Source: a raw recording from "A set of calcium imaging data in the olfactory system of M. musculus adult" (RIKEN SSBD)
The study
In vivo two-photon GCaMP imaging of sensory neurons, their axon terminals in glomeruli, and mitral/tufted cells in adult mice, comparing activity during nasal airflow and during odors at several dilutions.

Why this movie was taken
It is one recording of many, an odor trial in a living, tracheotomized mouse. GCaMP3 (brighter when calcium rises) is in olfactory bulb mitral/tufted cells, probably their dendrites in glomeruli (inferred). Odor: hexylaldehyde, 1:100 (from the file name). Artificial sniffing, one cycle per 0.6 s (inferred). Stimulus times are not recorded; onset near 55 s is inferred from sampled trials of this series, and the end is unknown. Both panels show the same 509 x 509 µm field. Left: fluorescence, gray. Right: dF/F against the mean of 48-53 s: black no change, red +30%, yellow +80%, white +150% or more, blue -25%, cyan -50%. 88 frames, 0.429 s apart, cover 39.9 to 77.3 s of 81 s. Frames are 3-frame running means, dF/F is blurred, and motion and bleaching are uncorrected. Single sniffs cannot be resolved; fast flicker or banding may be aliasing.

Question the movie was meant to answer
Does mitral/tufted calcium signal change around the odor presentation, and if so where, when, in which direction and for how long?

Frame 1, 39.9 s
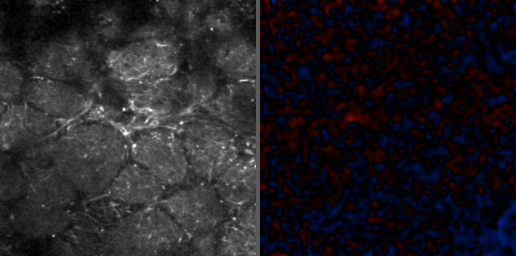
The mitral and tufted cells, the output neurons of the olfactory bulb, appear to be in their pre-odor state, with no clear glomerulus-wide calcium change. GCaMP3 outlines rounded, fine-textured territories separated by dark seams. These are probably glomeruli filled with apical dendritic tufts, with unlabelled periglomerular cells and glia between them. The brighter fibers running along the seams are probably dendrites entering or passing between glomeruli.

In the mouse bulb, sensory axons carrying one receptor type converge on each glomerulus and release glutamate onto these tufts. The resulting depolarization lets calcium in through voltage-gated channels and NMDA receptors, while periglomerular and other interneurons inhibit the output cells. Sensory neurons can also respond to airflow itself, so artificial sniffing may already be driving the circuit. Hexylaldehyde will test which glomeruli add calcium to that background and which lose it.

For now, dF/F is mostly a fine mottle that ignores glomerular borders, as expected of noise. Calcium signal is slightly higher at the fiber junction between glomeruli and lower in a patch at one edge of the field. Because the reference is 48-53 s, that lower patch means dimmer than a few seconds later, so it could reflect spontaneous activity, drift or slight motion rather than inhibition.

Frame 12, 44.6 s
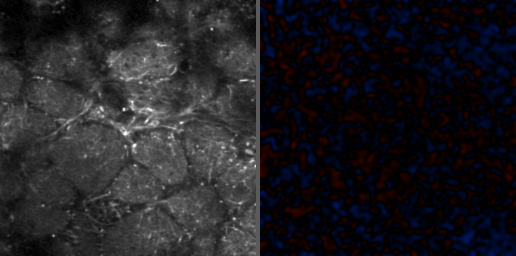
The mitral and tufted cells hold a steady average calcium level through these five seconds before the inferred odor onset. The slight excess at the fiber junction is gone within a second. The territory at the dim edge swings a few percent above reference between about 41 and 44 s, highest near 43.8 s, and is back at reference by 44.6 s. This back-and-forth argues against steady bleaching or a lasting inhibition there.

Under the mottle, that edge territory (at 42.0 and 43.8 s) and one small glomerulus below the fiber junction (at 42.0 and 43.3 s) swing by one to a few percent, a hint of a pulse about every 1.5 s. A 0.6 s sniff cycle sampled every 0.43 s would appear at just that slow rate, so airflow may already be driving these output cells, although noise is not excluded over so few cycles. In other work airflow sets a glomerulus-specific basal activity in the bulb (PMC13116878).

A flat average therefore does not mean silent cells. Each frame averages about two sniffs, which hides most of any calcium that enters and clears on every cycle. The tufts also keep their shape and position, so a later change confined to one glomerulus would be hard to blame on tissue movement.

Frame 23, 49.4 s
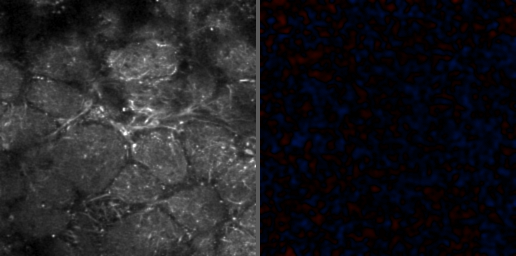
The mitral and tufted cells stay at their pre-odor calcium level, and no glomerulus shows a sustained change. The closest thing to a unit-like signal is a brief rise at 47.6-48.1 s, about +4%, that fills one small glomerulus just below a larger, wedge-shaped glomerulus beside the fiber junction. It has faded by 48.5 s and is slightly below reference at 48.9 s. The wedge itself does not take part: it is slightly low, about -2%, at 47.2 s.

The same small glomerulus also lifts at 45.1 and 46.8 s, so its rises recur about every 1.5 s, the rate at which 0.6 s sniffs would alias here. Airflow-driven calcium in these output cells explains that better than one spontaneous burst, though sister cells exciting one another could enlarge the 48.1 s peak. A small spot at the edge of the field, beside bright puncta, also brightens briefly, from local calcium entry or slight tissue movement.

The weak, scattered dip at 49.4 s crosses glomerular borders, so it does not point to inhibition of particular output cells. The quieter map partly reflects this frame's inclusion in its own reference period.

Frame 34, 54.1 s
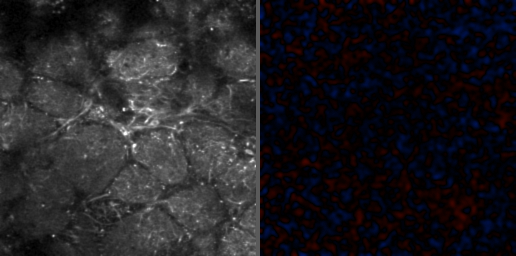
The mitral and tufted cells show no odor-like response yet, but some glomeruli pulse rhythmically, each in its own phase. In the small glomerulus below the wedge, calcium signal is low at 50.2 s, high at 51.1 s (about +3.5%), then low again at 51.9 and 53.2 s. The wedge above it is slightly low at 53.2-53.7 s. The puncta-rich glomerulus beside the wedge instead peaks at 50.2 s. Opposite signs in neighbours argue against a shared focus or laser change.

Across the whole pre-odor period the small glomerulus and the puncta-rich one swing nearly out of phase with a period of about 1.5 s, as do the territory at the dim edge and the dim glomerulus beside the oval one, each with its own timing. The large glomerulus beside the wedge and the puncta-rich one at the opposite edge do not. Two repeat trials show nearly the same map. Artificial sniffs every 0.6 s, sampled too slowly, would give exactly this period, so airflow is probably driving calcium in a fixed subset of glomeruli at different sniff phases. Spontaneous bursts would not be expected to keep such timing.

At 54.1 s a faint rise of about 2-3% covers part of the glomerulus just below and beside the wedge. It is no stronger than these swings, so only persistence would mark it as an odor response.

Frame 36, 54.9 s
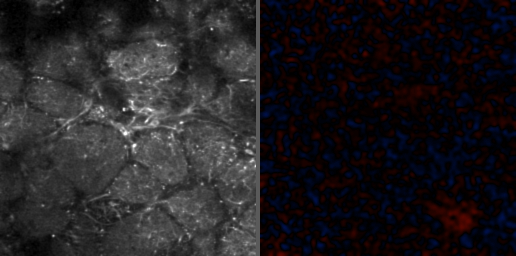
One group of mitral and tufted cells may be starting its odor response, but the change is still very small. In the glomerulus just below and beside the wedge, the faint rise of 54.1 s continues at 54.5 and 54.9 s, covering most of the tuft and staying largely within the glomerular border. It averages only about +4%, no more than a brief rise in the same glomerulus at 42.0 s, so persistence over three overlapping frames is its main distinction. Two repeat trials of the same odor show no such rise at 54.1-54.5 s. In both, however, this glomerulus is the first to rise strongly, at 54.9 s (about +9% and +19%). The earliest part here is therefore probably background activity, and the 54.9 s frame may hold the first odor-driven calcium.

Probably this glomerulus's receptor binds hexylaldehyde well, so its sensory axons release more glutamate and the shared tufts depolarize, letting calcium in. GCaMP3's slow decay would let successive sniffs add up.

A weaker rise appears at 54.9 s in the fiber-rich territory beneath the oval glomerulus, about +3%. The wedge and its puncta-rich neighbour look slightly low; this is within the flicker, so lateral inhibition cannot be claimed.

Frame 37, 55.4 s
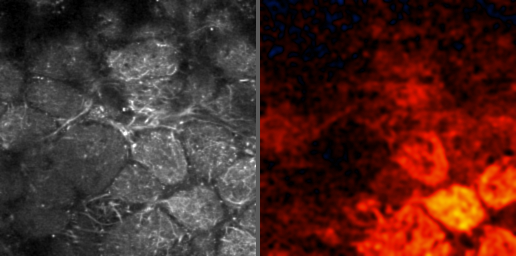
The mitral and tufted cells are now clearly answering the odor, and several glomeruli join within one frame. The glomerulus that was faintly raised in the last frames leads at roughly +60-80%. Its neighbour at the edge of the field, the large one below and a corner glomerulus reach about +30-50%, as does the wedge. Because each frame averages three, the underlying jump is probably steeper. The tufts brighten in place while most seams stay low, so movement cannot explain it.

The early leader is also the strongest, here and in two repeat trials, which fits a receptor well matched to hexylaldehyde driving its output cells to threshold sooner; the others probably follow with weaker or later input. In the wedge, calcium rises slightly more in the rim than the core, perhaps because dendrites are unevenly recruited. The wedge's puncta-rich neighbour has also begun to rise, to about +16%.

The large glomerulus beside the wedge stays near baseline, from poor tuning or balancing inhibition. The weak, diffuse rise elsewhere may be low-level excitation or out-of-focus light. The wedge's low value at 54.9 s was not lasting inhibition.

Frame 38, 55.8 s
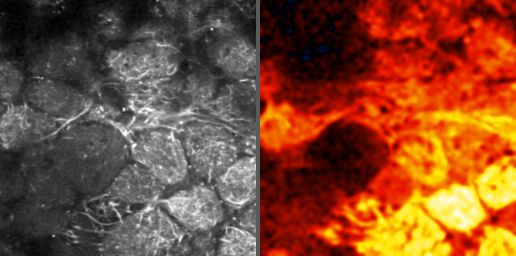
The mitral and tufted cells are now in the steep phase of their odor response, and most glomeruli in the field have joined. The leading glomerulus nears the top of the scale, roughly +120-150%; its edge neighbour, the large glomerulus below and the corner one reach about +80-100%. The wedge's puncta-rich neighbour climbs from about +16% to around +50%, and a puncta-rich glomerulus at the opposite edge follows closely, from about +14% to +50%. Strong and weak glomeruli largely keep their order, as expected if receptor affinity sets each one's drive at this high odor concentration.

Calcium also rises along the fibers between glomeruli, to about +70-80% in the bundle running from the junction. If these are dendrites, spikes are probably propagating through them and opening calcium channels beyond the tufts.

The large glomerulus beside the wedge stays near baseline with a sharp border. That argues against a global brightness change and limits how much stray light can explain elsewhere. Its cells may lack drive or be held by inhibition, but none fall clearly below baseline.

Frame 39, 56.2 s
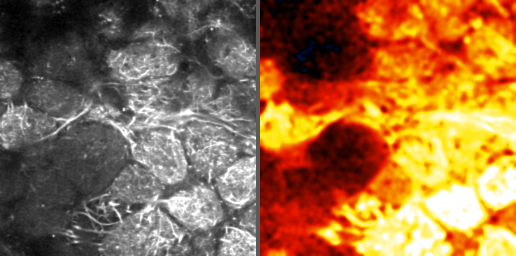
The mitral and tufted cells are still gaining calcium, and the weaker glomeruli are now catching up. The leading glomerulus and its edge neighbour reach the display ceiling of +150%, so their further growth is hidden. The puncta-rich glomerulus at the opposite edge climbs from about +50% to +80-100%, and the wedge fills in until its core nearly matches its rim. Successive sniffs are probably adding calcium faster than the cells clear it and GCaMP3 decays.

The fibers at the junction now reach about +80-120%, consistent with spikes or spreading depolarization opening calcium channels in dendrites between glomeruli.

The small glomerulus between the wedge and the large glomerulus below it lags at about +50%, while the large one beside the wedge stays within about +10%. The dim glomerulus beside the oval one, on the side away from the fibers, is also flat. Its slightly negative patches are too faint and fragmented to show inhibition yet. These sharp contrasts point to glomerulus-specific drive, though low sensory input and active inhibition remain indistinguishable here.

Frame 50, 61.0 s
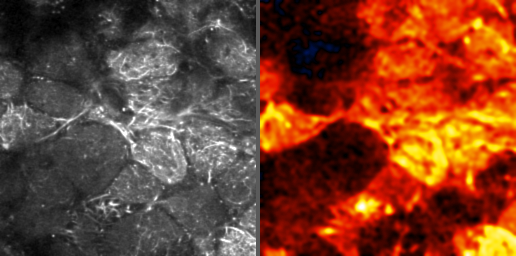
The mitral and tufted cells now split into two response types: some glomeruli switch off while others stay active. The earliest and strongest, the leading glomerulus and its edge neighbour, fall from +150% or more at 56.2 s to about +40% at 58.0 s and near baseline by 61.0 s. The large glomerulus below holds through 57.1 s, then collapses too. Yet the wedge, its puncta-rich neighbour and the corner glomerulus remain around +60-100%, so peak size did not predict duration.

Simple odor washout fits poorly, since the best-tuned glomeruli should then fade last. Probably strong drive brings its own shutdown, through sensory-neuron adaptation or spike block, or GABAergic feedback onto axon terminals and tufts. Without stimulus times, afterdischarge in the persistent glomeruli remains possible.

The interglomerular fibers peak near 57.1 s and decline slowly. A few processes beside the silenced glomeruli stay high, so they probably belong to other output cells.

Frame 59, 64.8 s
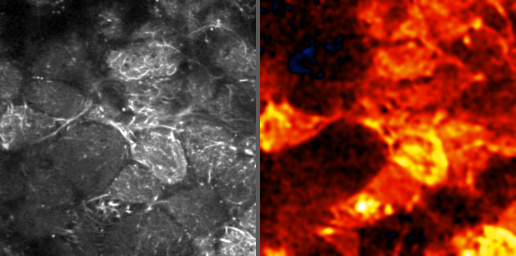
The output cells keep switching off glomerulus by glomerulus rather than all at once. The glomerulus in the corner above the fiber territory is next: it eases from about +60% to +50% by 60.5-61.4 s, then falls to about +20% by 63.5 s. In two repeat trials it is still near +50% at that time, so its shutdown is less fixed than the others. The fiber bundle running from the junction to the near edge drops from about +60% to +35% over the same period, continuing the decline already under way at 61.0 s. Those fibers may be dendrites of the same cells or of the wedge's puncta-rich neighbour, which also declines partially.

The wedge, the opposite corner glomerulus and the puncta-rich glomerulus at the far edge decline only slightly. GCaMP3 decay alone would not sustain them this long, so calcium entry continues. In the wedge and the oval glomerulus it still pulses by about 3% every 1.5 s, the alias of a 0.6 s sniff, here and in the repeats. Ongoing sniff-timed sensory input is therefore more likely than recurrent excitation alone.

A few thin processes and spots stay high within the fading glomerulus, suggesting that individual dendrites differ. The dim glomerulus beside the oval one stays slightly low in its core, about -4%, and the sniff-rate pulse it showed before the odor has disappeared, as in the repeats. Bleaching or drift would not remove a rhythm, so its airflow-driven activity is probably suppressed.

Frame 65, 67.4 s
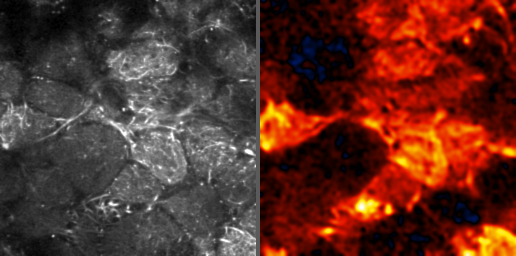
The persistent group of output cells begins to give way. After small changes up to about 66.6 s, the territory between the leading glomerulus's edge neighbour and the opposite corner glomerulus falls from about +40% to +20% by 67.4 s, and the corner glomerulus drops from about +75% to just under +60%. The wedge slips from about +65% to a little under +50%, and the oval glomerulus and the small one below the wedge also fade. Because these changes share a moment, their common excitation may be weakening, rather than each glomerulus adapting alone.

The far-edge glomerulus falls only slightly and the puncta cluster below the wedge stays above +100%, so bleaching alone cannot explain the fade.

The glomerulus that switched off by 63.5 s settles close to baseline, yet a few processes along its border stay raised, which supports their belonging to other cells.

Faint dips now speckle the leading glomerulus and the large one below it. Afterhyperpolarization or feedback inhibition could follow such strong firing, but these average levels are not yet below baseline. A process at the field edge brightens against the trend, from about +50% to nearly +70%, too much for the tiny drift of the tissue, so local calcium entry is more likely.

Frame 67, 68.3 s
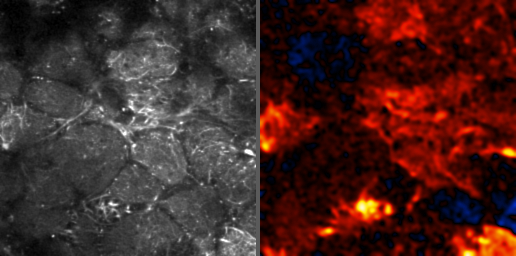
Much of the remaining active group of output cells now switches off almost together. Within about 0.9 s, calcium signal falls from about +47% to +15% in the wedge, with a similarly steep fall in its puncta-rich neighbour, from +33% to +12%. The oval glomerulus and the small one below the wedge drop close to baseline. The far-edge glomerulus halves, and its fibers toward the junction fade. The opposite corner glomerulus falls too, but more slowly, from about +58% to +43%.

The earlier glomerulus-by-glomerulus shutdowns suggested local causes. This synchrony instead suggests loss of a common drive, most simply the end of the odor. In two repeat trials the wedge and the far-edge glomerulus halve at the same frame, and the puncta-rich neighbour one frame earlier in all three, so the fall is probably locked to the stimulus and not a chance wave of inhibition. A focus shift would not repeat so precisely.

The puncta cluster and the fiber-rich territory beneath the oval glomerulus hold, so their cells may have lasting input or self-sustained firing. The leading glomerulus now averages slightly below baseline. The territory between its edge neighbour and the corner glomerulus dips further, to about -6%, and the dim glomerulus beside the oval one stays low. Both pulsed at the sniff rate before the odor, so their dips may be loss of airflow-driven calcium.

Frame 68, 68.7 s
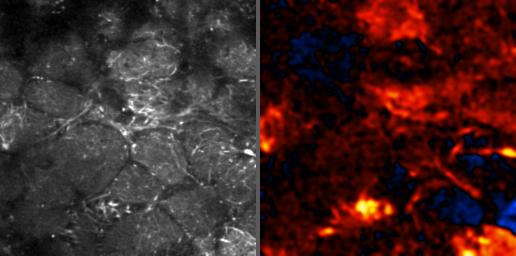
The shared shutdown is finishing in the wedge and its puncta-rich neighbour. Calcium signal in the wedge falls from about +15% to +8%, while the neighbour's tuft nears baseline and dips slightly below it in patches. The whole fall takes little more than a second, so calcium entry probably stopped abruptly, leaving clearance and GCaMP3 decay, stretched by averaging, to set the tail.

Within the puncta-rich glomerulus, thin processes stay well above the surrounding dips, as does one along its border with the wedge. They are probably dendrites of cells with separate drive, or slower to clear calcium. Their survival argues against a focus loss dimming everything.

The strongest dip is in the territory between the leading glomerulus's edge neighbour and the corner glomerulus, where calcium was high moments ago: it deepens to about -12%. The edge neighbour itself is near baseline, and the dim glomerulus beside the oval one does not deepen. The measured drift of the tissue is far too small to produce this, so suppression is the better reading. It could be afterhyperpolarization, inhibition or weaker input; in other work, suppressed calcium in these cells nearly always came with suppressed glutamate input (PMC8059884).

The far-edge glomerulus fades further and the opposite corner one keeps sliding, to about +38%. The fiber-rich territory and puncta cluster hold, so their cells probably retain some excitation.

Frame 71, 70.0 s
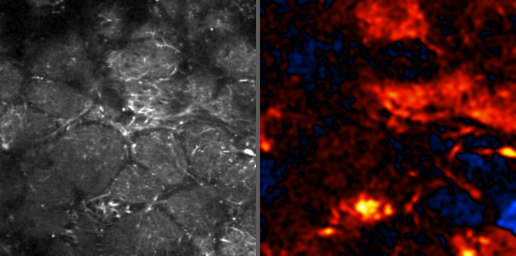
Some output cells regain calcium while their neighbours finish shutting down. In the territory between the fiber-rich region and the near edge of the field, signal climbs from about +15% to +25%, higher in places, and merges with the fiber-rich tuft, which also edges up. These cells may be rebounding as lateral inhibition from the silenced glomeruli lifts, or answering odor offset. Recurrent excitation could then sustain them. The same rise appears in two repeat trials, so a chance focus shift is unlikely.

The wedge and oval glomerulus reach baseline, and the far-edge glomerulus fades to scattered spots. The opposite corner glomerulus, already falling at 68.7 s, drops from about +38% to +17%, leaving a few bright spots. Its decline began with the others but runs over several seconds, so its input probably fades more slowly or its cells clear calcium more slowly. The puncta cluster still holds.

The dip in the leading glomerulus persists at about -4%, while the territory between its edge neighbour and the corner glomerulus deepens to about -17%. The dim glomerulus beside the oval one stays about -2%. So uneven a pattern makes a field-wide drift a poor explanation. Because the deepest dip is in a territory that pulsed with airflow before the odor, loss of that background drive probably contributes, besides post-excitatory suppression.

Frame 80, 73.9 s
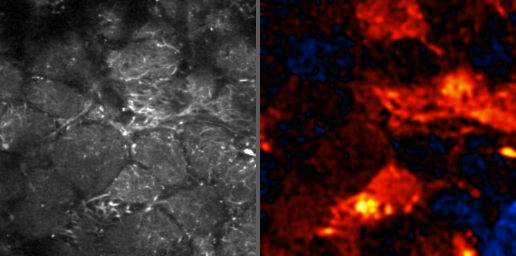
A second, slower wave of excitation is building in selected output cells. In the small glomerulus below the wedge, which had fallen near baseline at 68.3 s, calcium starts rising by about 70 s and reaches about +25% by 73.9 s. The tuft brightens up to its own border while the adjoining wedge stays at baseline, so a focus shift fits poorly. This ramp takes about four seconds, against about one for the first response. That suggests gradual release from inhibition, an odor-off response or recurrent excitation among sister cells, rather than a fresh odor pulse. It also appears in two repeat trials, so it is probably tied to the stimulus.

The territory beside the fiber-rich tuft also keeps climbing, concentrating in one rounded patch at about +45%, probably a single glomerulus.

The dip in the wedge's puncta-rich neighbour is slight, about -3% at 70.9-71.3 s, and recovers, but it stays low longer in the repeats, so its timing is not firm. The wedge does not leave its noise level. The leading glomerulus stays near -4% and its edge neighbour is back at baseline. The territory between that neighbour and the opposite corner glomerulus recovers only partly, from about -17% to -11%. The corner glomerulus itself has sunk from about +17% to -8%, apart from a few bright spots, so its cells too are now probably suppressed.

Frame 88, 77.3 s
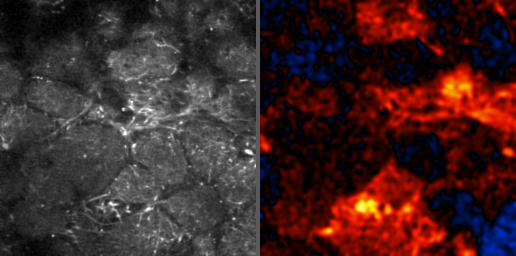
The late wave of excitation now recruits output cells that had already fired and fallen silent. In the large glomerulus beneath the puncta cluster, which collapsed after 57.1 s, calcium is near +5% at 74.3 s, lifts by 75.2 s and averages about +20-25% by 76.9 s, with its brightest parts near +35-40%, holding at 77.3 s. The leading glomerulus's edge neighbour also begins to rise, to about +8%. The rise stops sharply at the leading glomerulus, which remains slightly below baseline, so a focus shift is unlikely. In two repeat trials both glomeruli rise again at this time, more strongly, so the wave is probably tied to the stimulus.

These cells were therefore suppressed or adapted rather than damaged. Inhibition may lift and sister cells re-excite one another, or receptors silenced by strong odor may recover enough to answer a remaining trace. Output cells that respond to falling concentration are known in other work (PMC6397952). The small glomerulus above eases from about +25% to +18% and then holds, and the puncta cluster and the patch beside the fiber-rich tuft stay active.

The puncta-rich neighbour of the wedge shows no lasting dip, and the wedge stays within its noise. Real decreases persist elsewhere: about -12% in the opposite corner glomerulus and -10% in the territory beside it. The odor's effects thus probably outlast the first response by many seconds in some glomeruli, upward in some and downward in others.

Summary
Mitral and tufted cells collect sensory-axon input through dendritic tufts in glomeruli, while local interneurons inhibit them. From 39.9 to 53 s their average calcium was steady, but a few glomeruli pulsed by one to a few percent about every 1.5 s, as aliased 0.6 s sniffs would, so airflow probably drove them. One glomerulus led the odor response at 54.9-55.4 s, and most of the field joined by 55.8 s, the strongest reaching the +150% ceiling by 56.2 s. Fibers between glomeruli, probably dendrites, peak near 57.1 s.

Responses then diverged. The two strongest glomeruli were near baseline by 61.0 s, while the wedge, its puncta-rich neighbour and others stayed high until a shared fall at 67.4-68.7 s; a corner glomerulus fell with them but more slowly. A puncta cluster held to the end, and the large glomerulus beside the wedge barely responded. From about 69 s slower excitation built in a few territories, and by 76.9 s it included a glomerulus silent since its early collapse. Receptor tuning probably sets who responds, while adaptation, inhibition and recurrent excitation among sister cells probably set how long; none was measured here.

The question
The movie answers largely. Calcium clearly rises in most glomeruli, starting at 54.9-55.4 s, just where odor onset is inferred (the faint 54.1 s rise is no larger than background). Duration varies: about 4-5 s in the early-collapsing glomeruli, about 13 s in the wedge group (68.3 s), and over 20 s in the puncta cluster (77.3 s). Two repeat trials show the same onset, shared fall and late rises, so these are probably locked to the stimulus, and the fall near 67-68 s probably marks odor end.

Decreases are smaller but real in places: about -17% at 70.0 s in the territory between the leading glomerulus's edge neighbour and the corner glomerulus, and -12% in that corner glomerulus by 77.3 s. The leading glomerulus stays near -4%. The dim glomerulus beside the oval one sinks a few percent and loses its sniff-rate pulse, which bleaching or drift would not do. Those in the wedge are within noise. Without stimulus times or a no-odor control, exact latency, odor causation and on- versus off-responses remain open.

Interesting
1. The strongest, earliest glomeruli shut down first, in all three trials. Strong drive may cause sensory adaptation, spike block or feedback inhibition. The sequence is clear, the mechanism a guess. In other work, raising concentration made glutamate input adapt strongly in many glomeruli but not all (PMC8059884), which favors a change in the input. Image sensory axons and output cells together across dilutions, then block GABA receptors.

2. Glomeruli re-excite late, including the large one beneath the puncta cluster and, in the repeats more strongly, the leading glomerulus's edge neighbour, while the leading glomerulus stays low (77.3 s). This could be an odor-off response, release from inhibition, recurrent excitation or recovery of receptors to a remaining trace. I am confident of the rise and that it repeats, but not of its cause. Record odor valve timing, vary odor duration and include blank trials.

3. Glomeruli that pulse with airflow before the odor include two that later fall below baseline with their pulse reduced or lost: the dim one beside the oval and the territory beside the corner glomerulus. The odor may suppress airflow-driven activity there. Confidence is moderate, because the pulse is aliased and the sniff period inferred. Image faster than the sniff cycle, and stop airflow before and after odor.

